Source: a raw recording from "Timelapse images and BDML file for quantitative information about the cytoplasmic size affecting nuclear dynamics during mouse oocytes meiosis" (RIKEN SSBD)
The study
The authors followed live mouse oocytes with normal, experimentally halved or experimentally doubled cytoplasm through meiosis I by 3D confocal time-lapse, to test whether and how cytoplasm size affects the acentrosomal spindle and chromosome alignment.

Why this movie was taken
It is one of several recordings of oocytes listed as having doubled cytoplasm, collected alongside other cytoplasm sizes for comparison. Magenta: chromosomes (H2B-mCherry). Green: microtubule-organising centres (mNeonGreen-Cep192). Label names are inferred from companion recordings. The spindle itself is unlabelled and may be seen side-on, tilted or end-on. The 53 µm field (0.133 µm per pixel) covers the chromosome region, not the whole cell. There are 82 frames; the interval is not recorded (3 or 5 min in other recordings, so about 243 or 405 min in total, inferred), nor is the time of nuclear envelope breakdown. Each frame is a maximum projection of 28 planes 1 µm apart, lightly smoothed, with fixed contrast per channel, so depth is lost. Stacks were apparently top-hat filtered and registered, so cytoplasm and overall drift are not shown. Sudden dimming may be loss of focus.

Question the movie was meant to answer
In an oocyte with doubled cytoplasm, how do the microtubule-organising centres and chromosomes change in arrangement and position over the recorded part of meiosis I?

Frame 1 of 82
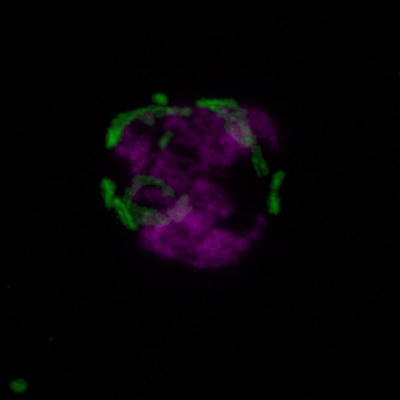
A mouse oocyte must build its first meiotic spindle without centrosomes. It relies instead on many acentriolar microtubule-organising centres (MTOCs), marked here by Cep192, which recruits pericentriolar material and promotes microtubule nucleation. From other work, dynein stretches MTOCs along the nuclear envelope around its breakdown, and KIF11 helps fragment them. Microtubules then form a ball around the chromosomes, and the MTOCs sort toward two poles as the bivalents (paired homologues) become attached and align. The experiment asks whether doubling the cytoplasm, which may supply more spindle material, changes this sorting or chromosome alignment.

The oocyte is now probably close to nuclear envelope breakdown. Its MTOCs lie as long, curved ribbons and plaques over a roughly spherical surface about 22 µm across, close to the expected size of the oocyte nucleus, as if still moulded to the envelope. The chromatin inside is diffuse and spread through that volume, with no separate bivalents resolved. A dark pocket within it may be the nucleolus or its remnant. No two-pole arrangement exists: MTOCs sit around much of the periphery, and those projected over the chromatin probably lie on its near or far face. One separate MTOC lies well away in the cytoplasm. The envelope itself is unlabelled, so whether it is intact remains uncertain.

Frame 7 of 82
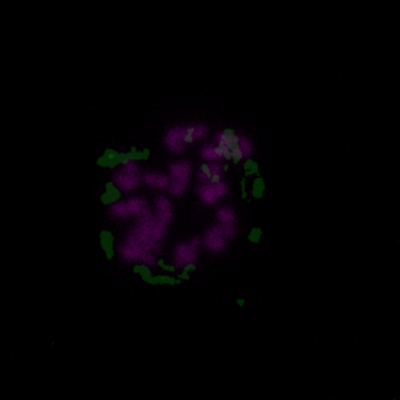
The oocyte has probably passed nuclear envelope breakdown and is condensing its chromosomes while the MTOCs start to break up. The chromatin first draws together, from about 22 to 17 µm by frame 4, as expected once an envelope no longer holds it open. Over the next three frames it resolves into compact bodies separated by gaps, probably single or touching bivalents, and spreads slightly again around a chromatin-poor centre. Growing microtubules may be pushing them outward, but the spindle is unlabelled.

The long MTOC ribbons shorten into separate plaques, and one patch over the chromatin becomes a cluster of small fragments by frames 5–6. This fits the known stretching and KIF11-assisted fragmentation. The pieces still ring the chromosomes on most sides, so no poles have been sorted. Cep192 signal falls, but H2B dims too, so bleaching or focus could explain this without Cep192 loss.

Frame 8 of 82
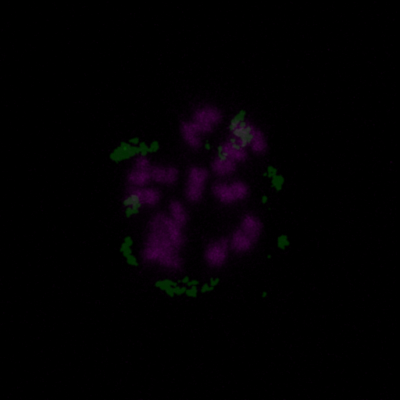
The bivalents separate and move outward, which suits the microtubule-ball stage, while the MTOCs appear to break into smaller pieces. Around the chromosomes, the nearly continuous Cep192 arc on one side now shows as a row of small fragments. The plaques on the adjacent flank, and the cluster over the chromatin, also look more broken. The largest ribbon, on the opposite side, only begins to notch. KIF11, which fragments MTOCs after envelope breakdown in mouse oocytes (PMC4501430), could pull the pieces apart along newly formed microtubules. Cep192 is now so dim, however, that weak stretches of an intact ribbon could drop out of view and leave similar gaps.

Several bivalents now stand out as separate rods, and the chromosome group lengthens along one axis from about 19 to 22 µm, with its outermost bivalent moving away from the rest. Outward pushing on chromosome arms by growing microtubules, for example through chromokinesins, could do this, though rotation in projection could contribute. One large chromatin cluster remains unresolved. MTOCs still lie on nearly all sides, so this slight elongation is not yet evidence of a spindle axis.

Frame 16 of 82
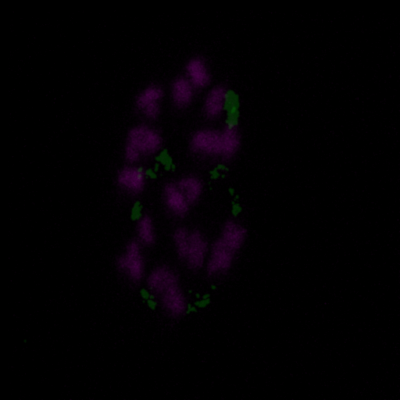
The oocyte's chromosome array is stretching along one axis, probably because the microtubule ball beneath it is elongating and carrying the bivalents on its surface. The array lengthens steadily from about 22 to 35 µm and ends slightly narrower, at 17 against 19 µm. This sustains the slight elongation seen earlier, so rotation alone is now a weaker explanation. The unresolved chromatin cluster also separates into individual bivalents, but they are spread along the whole length rather than aligned.

MTOCs are not yet sorted. Small clusters flank the outermost bivalent at one end. Near the other end, the fragments that lay beside the chromatin gather into a compact Cep192 body by frames 14–15, without any MTOC seen arriving from outside. Others remain midway along both flanks, so bipolarity is incomplete. The largest ribbon thins and shows as scattered pieces by frame 12, but true fragmentation cannot be told from loss of weak signal: both labels dim together to a minimum around frames 11–13, then recover. A shared optical or stage-linked change is therefore more likely than lasting Cep192 loss. Similar early dips in other oocytes of this study argue against chance loss of focus.

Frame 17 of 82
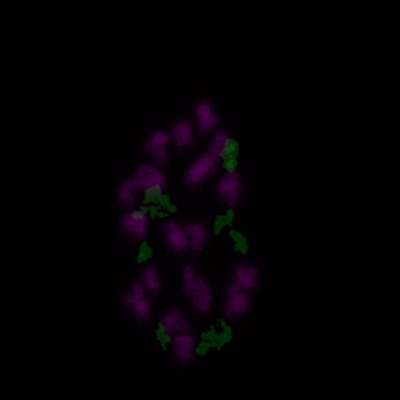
The array stops lengthening over this interval, staying near 35 µm, and the MTOCs make no measurable progress toward the poles. The Cep192 clusters midway along both flanks keep almost the same positions relative to the chromosomes, as do the compact body near one end and the clusters beside the outermost bivalent at the other. One interval is too short to call this a stall, but sorting still lags behind elongation.

Locally, neighbouring bivalents become easier to tell apart. The wide chromatin mass near the compact MTOC is now an oblique rod and a second body, and the mass at the opposite end also shows two parts. Probably these are touching bivalents shifting or rotating on the microtubule array, not homologues separating, since chromosomes remain spread along its whole length.

Scattered Cep192 fragments also look larger and more joined. Motors such as dynein could be clustering them, but they cover more area without moving far, so changed focus or filtering could equally explain this.

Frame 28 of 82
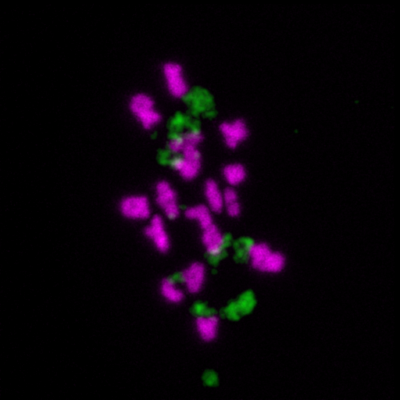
The MTOCs are now sorting toward the two ends, so the lag in the last interval was not a lasting stall. By frame 21 the compact Cep192 body and the large flank cluster have converged near one end. A smaller flank MTOC splits between frames 19 and 23; its pieces separate and appear to go to opposite ends. The pair on the other flank shifts toward the far end, where scattered fragments have compacted into a larger body. Antiparallel microtubule sliding by KIF11 could drive the separation, and dynein the clustering.

The chromosome array reaches about 40 µm around frame 23, then settles near 37 µm. Many bivalents are now compact rods roughly parallel to the long axis, suggesting tension or microtubule guidance, but they remain spread along it and some lie beyond the MTOCs, so there is no plate. A cytoplasmic MTOC lies about 5 µm beyond one end, possibly being recruited. Both labels brighten, so extra Cep192 recruitment cannot be inferred.

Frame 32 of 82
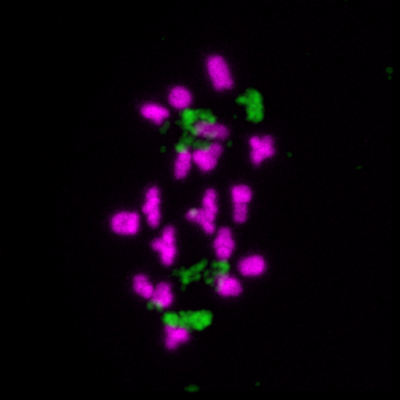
The oocyte's MTOCs are sorting more clearly into two end groups. The middle of the array, nearly free of Cep192, widens from about 9 to 14 µm, mostly by frame 31, consistent with KIF11-driven antiparallel sliding. Only a small spot remains on a central bivalent. Clustering is uneven: two polar MTOCs join into one bar at one end, but at the opposite end the large MTOC parts from its neighbouring cluster, leaving a broad, split pole. Their earlier convergence may therefore have been partly projection overlap. Looser fragments still sit inside both ends.

The bivalents show no plate. The array lengthens slightly, to about 40 µm, and swings by more than 20°. Paired bodies near both ends separate, giving roughly 20 bodies, the number of bivalents in mouse, so these are probably resolved neighbours, not parting homologues. The cytoplasmic MTOC gets no nearer and fades, perhaps leaving the imaged depth, so its recruitment is unsupported.

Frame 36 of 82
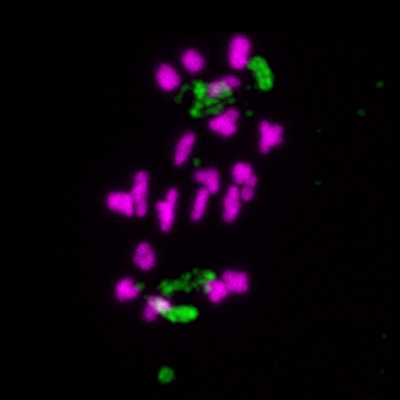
The oocyte's spindle poles are separating further, and some bivalents are beginning to move inward, away from them. The outermost MTOCs spread from about 30 to 34 µm apart and the Cep192-poor middle widens from about 14 to 20 µm, while the chromosome array stays near 40 µm. MTOCs are therefore moving outward relative to the chromosomes, as KIF11-driven sliding would predict. At one end, the two loose clusters join and approach the polar bar; the other pole remains split. The small central spot leaves its bivalent and nears the split pole.

Around eight bivalents now occupy a loose midzone about 9 µm deep, many roughly parallel to the axis. Near both poles, a bivalent shifts several micrometres inward, probably through kinetochore attachments or arm-pushing chromokinesins. Others remain at or beyond the poles, so this is early, incomplete congression, not a plate.

The cytoplasmic MTOC brightens again by frame 33 but comes no closer, so its fading was probably a change of depth.

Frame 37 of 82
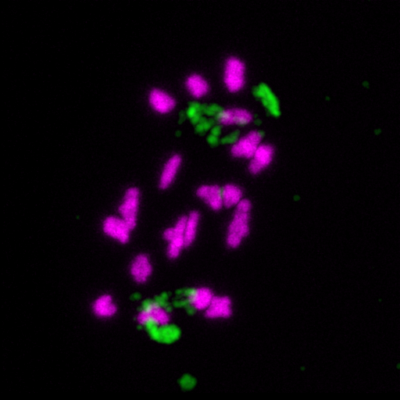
The oocyte's spindle tilts as a unit without lengthening this interval. The outermost MTOCs remain about 34 µm apart and the Cep192-poor middle stays near 20 µm, while the pole-to-pole line swings by about 5°. The chromosome array shortens by only about 1.5 µm, and the far bivalents at the split pole largely move with the MTOCs there, so tilt in projection may explain much of this.

At the more compact pole, the loose Cep192 strip divides. Its larger part meets the polar bar around a bivalent, while the rest stays beside another bivalent, suggesting uneven clustering, perhaps by dynein. The split pole remains split.

Two midzone rods draw together side by side, probably through shared microtubule bundles or arm contact. The midzone remains 9 to 10 µm deep and polar bivalents persist, so congression has not clearly advanced. A faint spot now projects between midzone bivalents; if it is the earlier central spot, it is no longer nearing the pole.

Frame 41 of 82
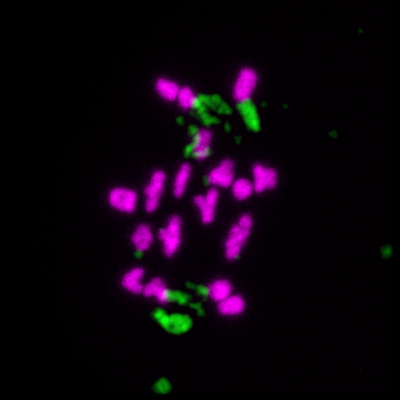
The oocyte's spindle is congressing more bivalents while its poles draw closer together. The outermost MTOCs come from about 34 to 29 µm apart, fairly gradually. Tilt in depth may contribute, but the bivalents' inward shifts are uneven, so tilt cannot explain everything. At the split pole, two bivalents enter the midzone. A third turns from across the axis to along it by frame 39, as expected if its kinetochores are coming under opposing pulls. Two or three also move inward at the other pole. About ten bodies now occupy a loose midzone 13 µm deep, but at least three bivalents still lie at or beyond the split pole, so there is no plate.

The split pole also narrows as its bar approaches the main cluster, perhaps through dynein, while part of that cluster peels inward along the turning bivalent. A Cep192 spot near the opposite pole also follows a bivalent inward, suggesting that some MTOCs are coupled to chromosome-bound microtubules. The two midzone rods paired earlier part by frame 38, so that pairing was transient.

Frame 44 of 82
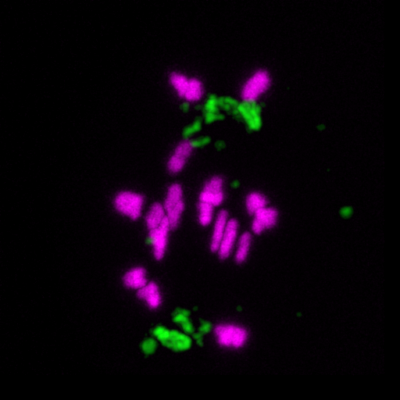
The oocyte's spindle lengthens again while a cytoplasmic MTOC comes up to one pole. The pole MTOCs part from about 29 to 31 µm, mostly after frame 42, reversing some of the recent shortening. The cytoplasmic MTOC approaches the compact pole from about 8 to 3 µm and lies against its bar by frame 44, still as a separate body. Dynein probably hauls it in along microtubules, but contact in projection does not show that it has joined the pole. A second MTOC also nears the spindle flank. At the split pole, bar and main cluster meet in a continuous arch by frame 42.

Congression is uneven. The midzone tightens from about 13 to 11 µm, with several rods now side by side along the axis. The turning bivalent advances inward, leaving most Cep192 fragments at its poleward end, so MTOC coupling looks loose. One pair near the compact pole instead retreats to the bar's level, mostly after frame 43, perhaps through unbalanced kinetochore pulling. Bivalents still lie beyond the split pole, so there is no plate.

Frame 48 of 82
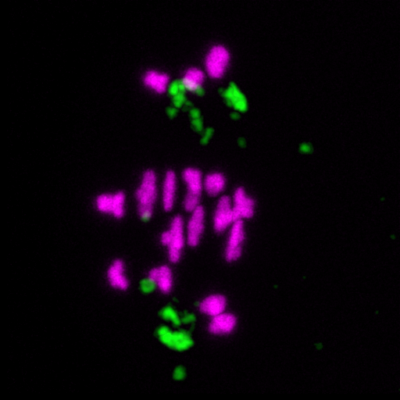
The oocyte's spindle gathers more bivalents into its midzone, but its poles remain unsettled. The turning bivalent joins the midzone around frame 47; about ten bodies now stand in two staggered tiers within 12 to 13 µm, mostly parallel to the axis. At the compact pole, the pair that had retreated moves about 3 µm back inward, mostly after frame 47, its touching members swinging round each other from side by side to one behind the other. That retreat was therefore reversible, probably reflecting shifting kinetochore attachments. On the other flank, the members of a second pair part sideways by frame 47. Three bivalents still lie beyond the split pole, so there is no plate.

The cytoplasmic MTOC that met the compact pole does not merge. It passes the bar and travels about 8 µm inward to overlap a bivalent. It may be moving along spindle-surface microtubules, or lie at another depth. Another MTOC approaches the split pole steadily, from about 18 to 12 µm, probably by dynein. That pole's arch opens again by frame 47, so its clustering was temporary or partly projection overlap.

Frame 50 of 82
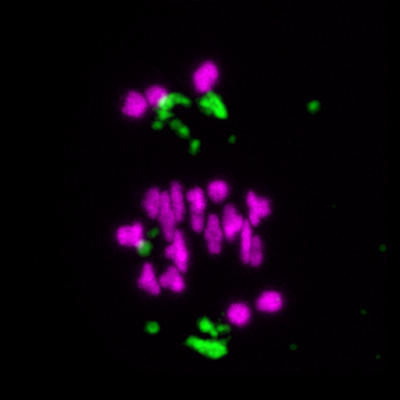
The oocyte's spindle turns by about 10° without lengthening (about 33 µm), and some bivalents shift within it. The two flanking bivalents nearest the midzone on the compact-pole side move 1.5 to 2 µm inward and close up sideways, so about 14 bodies now occupy a staggered zone some 15 µm deep. In the pair near that pole, one member moves about 3 µm inward, mostly after frame 49, and away from its partner, suggesting independent kinetochore attachments. Three bivalents remain beyond the split pole, so there is still no plate. Two midzone bodies resolve into neighbouring bivalents, probably because the spindle also rolls.

The MTOC that passed the compact pole continues inward, from about 7 to 13 µm, crossing one bivalent and reaching another, so it is not stably coupled to either. A second passes the bar along a similar path. Microtubule transport along the spindle surface is plausible, but depth is unknown. The MTOC nearing the split pole drifts back to about 13 µm, so its approach was not sustained.

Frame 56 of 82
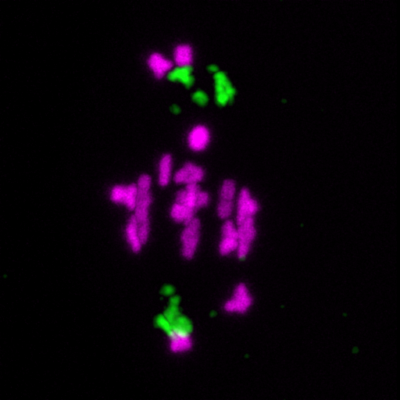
The oocyte's spindle finally brings in a long-stranded polar bivalent. One of the three beyond the split pole reaches the MTOCs by frame 54, passes between the clusters, and is about 6 µm inside by frame 56. This late, fast entry suggests new microtubule or kinetochore attachment, perhaps with kinesin-driven transport. Congression remains uneven: two stay outside, and near the compact pole one bivalent shifts to the MTOCs' outer side, though spindle turning may contribute. Pole separation stays near 33 µm; the midzone tightens slightly, to about 14 µm, with no plate.

The MTOC that had passed the compact pole, with its small companion, crosses the midzone and nears the split pole, mostly after frame 53. Dynein could carry it along microtubules focused there, so MTOCs can still be sorted late. The second MTOC, which had followed it past the bar, instead turns to the compact pole's inner edge. Polar fragments also consolidate, while the cytoplasmic MTOC near the split pole departs by frame 53.

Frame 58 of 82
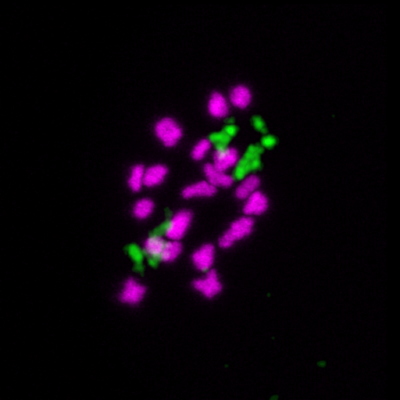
The oocyte's spindle turns by about 40° and tilts steeply in depth, showing its midzone obliquely. The pole MTOC groups draw in from roughly 31 to 20 µm apart, centre to centre, more than ordinary turning would give. Many bivalent rods foreshorten too, which favours tilt, though some real shortening cannot be excluded.

As the spindle tilts, its bivalents spread around a chromatin-poor centre. Midzone bodies on one face shift toward the split pole and others toward the compact pole, as expected for chromosomes on opposite faces of a barrel. The bivalents are therefore probably arranged as a ring or belt around the microtubules, which earlier side views compressed into staggered tiers. Overlap of MTOCs with bivalents at both poles is probably projection, not attachment.

The late-entering bivalent merges with the central group by frame 57, continuing its congression. Two still lie beyond the split pole and one beyond the compact pole. About 19 bodies are resolved, so homologues have not visibly separated.

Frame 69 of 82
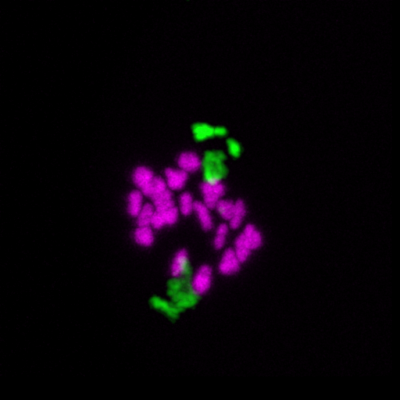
The oocyte's spindle turns nearly end-on and then side-on again, revealing its bivalents as a belt around it. From frames 60 to 63 most bivalents form a ring about 20 µm across, while the MTOCs of both poles project largely inside it. The two MTOC groups swap sides in projection around frame 61 and swap back by frame 64, so the spindle axis rocks through the line of sight. This supports the barrel arrangement inferred earlier and resembles the prometaphase belt known from normal-sized mouse oocytes (PMC12457643). A hollow bivalent is probably seen along its length, or closed by two chiasmata.

The MTOC clusters keep recognisable shapes throughout. The pole whose MTOCs remain in separate pieces is therefore the earlier split one, and the joined pole is the compact one. When they reappear by frame 67, no bivalent lies beyond the outermost MTOCs in this tilted view. One still sits among those of the split pole and then projects nearer the belt by frame 69, perhaps only through tilt; two remain beside the compact pole. The rest occupy a slanted belt, still no plate, and homologues remain together. The spindle spans about 26 µm, against 33 µm before, through shortening or residual tilt.

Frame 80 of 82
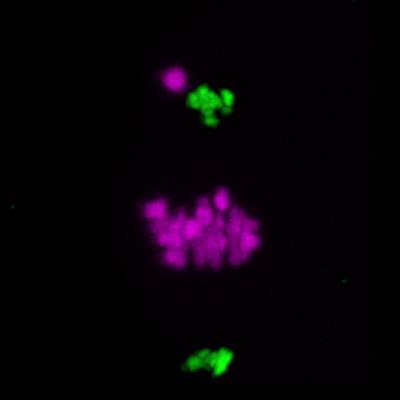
The oocyte's spindle now resembles metaphase, except for one bivalent stranded at a pole. The outermost MTOCs part from about 26 to 36 µm by frame 73, then plateau near 39 µm. Much of that fast phase is probably the spindle tilting back into view, though real elongation may add to it. The belt tightens from about 19 to 11 µm deep, mostly by frame 75, and its slant then levels. Two bivalents beside the joined pole enter it, and the rods lie side by side along the axis, probably under balanced kinetochore tension. Homologues remain together.

The stranded bivalent does not share in this. It comes clear of the belt by frame 72, about 12 µm from its centre and level with the MTOCs of the fragmented pole, the earlier split one. It then shifts to their outer side, about 20 µm away, by frame 77. Tilt contributes, but it clearly makes no progress inward, so a productive attachment to the opposite pole is unlikely. The neighbouring MTOCs touch it only on and off, at frames 75 and 78–79.

Both poles compact. A cytoplasmic MTOC approaches the fragmented pole from about 16 to 5 µm, apparently joining by frame 80, consistent with dynein transport.

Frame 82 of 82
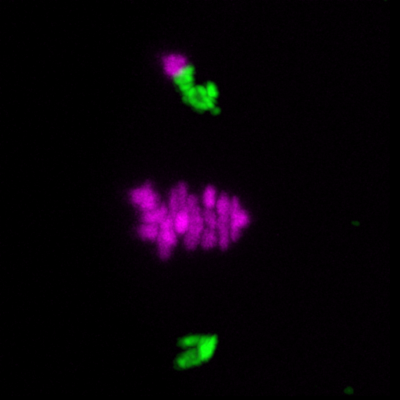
The oocyte ends the recording in a metaphase-like state, with one bivalent still uncongressed and no sign of anaphase. The belt remains about 10 to 11 µm deep at its extremes, but by frame 82 many bivalents appear as slender rods side by side along the axis, as expected when homologues are pulled toward opposite poles but still held by chiasmata. Slight rolling could also separate the rods in projection. The main MTOC groups stay about 34 µm apart, centre to centre, so the spindle is holding its length.

The stranded bivalent remains about 20 µm from the belt's centre. An arm of the fragmented pole's MTOCs, about 1 µm short of it at frames 80–81, overlaps it again at frame 82. They had also touched at frame 79, so this is a repeated, unstable contact, perhaps through linking microtubules or merely overlap in depth. The recently arrived MTOC apparently stays with that pole. The joined pole opens a cleft, so its compaction remains changeable.

In this doubled-cytoplasm oocyte, MTOCs sorted to two poles while congression remained incomplete; attributing that to size requires the other recordings.

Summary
A mouse oocyte builds its first meiotic spindle without centrosomes. Known mechanisms are MTOC fragmentation (PMC4501430), sorting by microtubule motors, and bivalent alignment through kinetochore and arm forces. Times assume 3 or 5 min per frame, counted from the start of recording.

At frame 1, MTOC ribbons appear moulded to a nucleus-sized surface around diffuse chromatin. By frame 8 (21 or 35 min) the ribbons have broken into pieces and bivalents are resolving. The chromosome array reaches about 35 µm by frame 16 (45 or 75 min), before MTOCs are sorted. Two MTOC groups separate between frames 17 and 36 (to 105 or 175 min). Bivalents then congress unevenly, with reversals; one long-stranded bivalent enters late, by frame 56 (165 or 275 min). A near end-on view at frames 60–63 shows a belt of bivalents around the spindle. The belt tightens to about 11 µm, mostly by frame 75 (222 or 370 min). The movie ends at frame 82 (243 or 405 min) metaphase-like, with one polar bivalent and no anaphase.

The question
The movie answers the descriptive question partly. MTOCs change from peripheral ribbons (frame 1) to dimly imaged pieces on many sides (frames 8–17), then to two pole groups (frames 32–36) that keep rearranging and end about 34 µm apart (frame 82). The split pole stays in pieces and can be followed through the turn; the other joins. Bivalents change from unresolved chromatin to an elongated, unaligned array (frame 17), a loose midzone (frames 41–56), a belt (frames 60–63) and a tight metaphase-like group with one outlier (frames 80–82).

Turning and projection make lengths uncertain, especially around frames 57–73, and the final outcome was not recorded. One doubled oocyte cannot show that size caused the slow or incomplete alignment. In one electrofusion control no bivalent is left at a pole by 144 or 240 min of its own recording. A second doubled oocyte brings every bivalent into its belt by frame 62 and begins separating homologues at frame 86, so a stranded bivalent is not inevitable. Recordings start at unmatched stages, so these are only suggestive.

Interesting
1. The chromosome array elongates while MTOCs still line its flanks, and bivalents lie beyond them (frames 16–28). Chromosome-associated microtubules may set the axis before MTOCs mark it. Confidence is low: microtubules are unlabelled, some Cep192 already lies near both ends, and the signal is near the detection limit at frames 9–15. Test: image microtubules and Cep192 more brightly in 3D, with KIF11 partly inhibited.

2. The last uncongressed bivalent stays at the more fragmented pole, the same pole that two bivalents lay beyond before the turn (frame 58). A Cep192 arm touches it only on and off (frames 75–82). It may lack biorientation, or an extra focus may hold it. Its position is clear; its identity with an earlier stranded bivalent and the link are uncertain. Test: label kinetochores and MAD2, check cold-stable microtubules, ablate the arm, and follow through anaphase.

3. MTOC traffic continues late: one passes the compact pole (frames 44–50), then crosses the midzone toward the other (frames 53–56), while others join or turn away. Pole composition may therefore stay changeable. Confidence in the movement is fairly high, in its route low. Test: photoconvert single MTOCs, track them in 3D, and inhibit dynein.

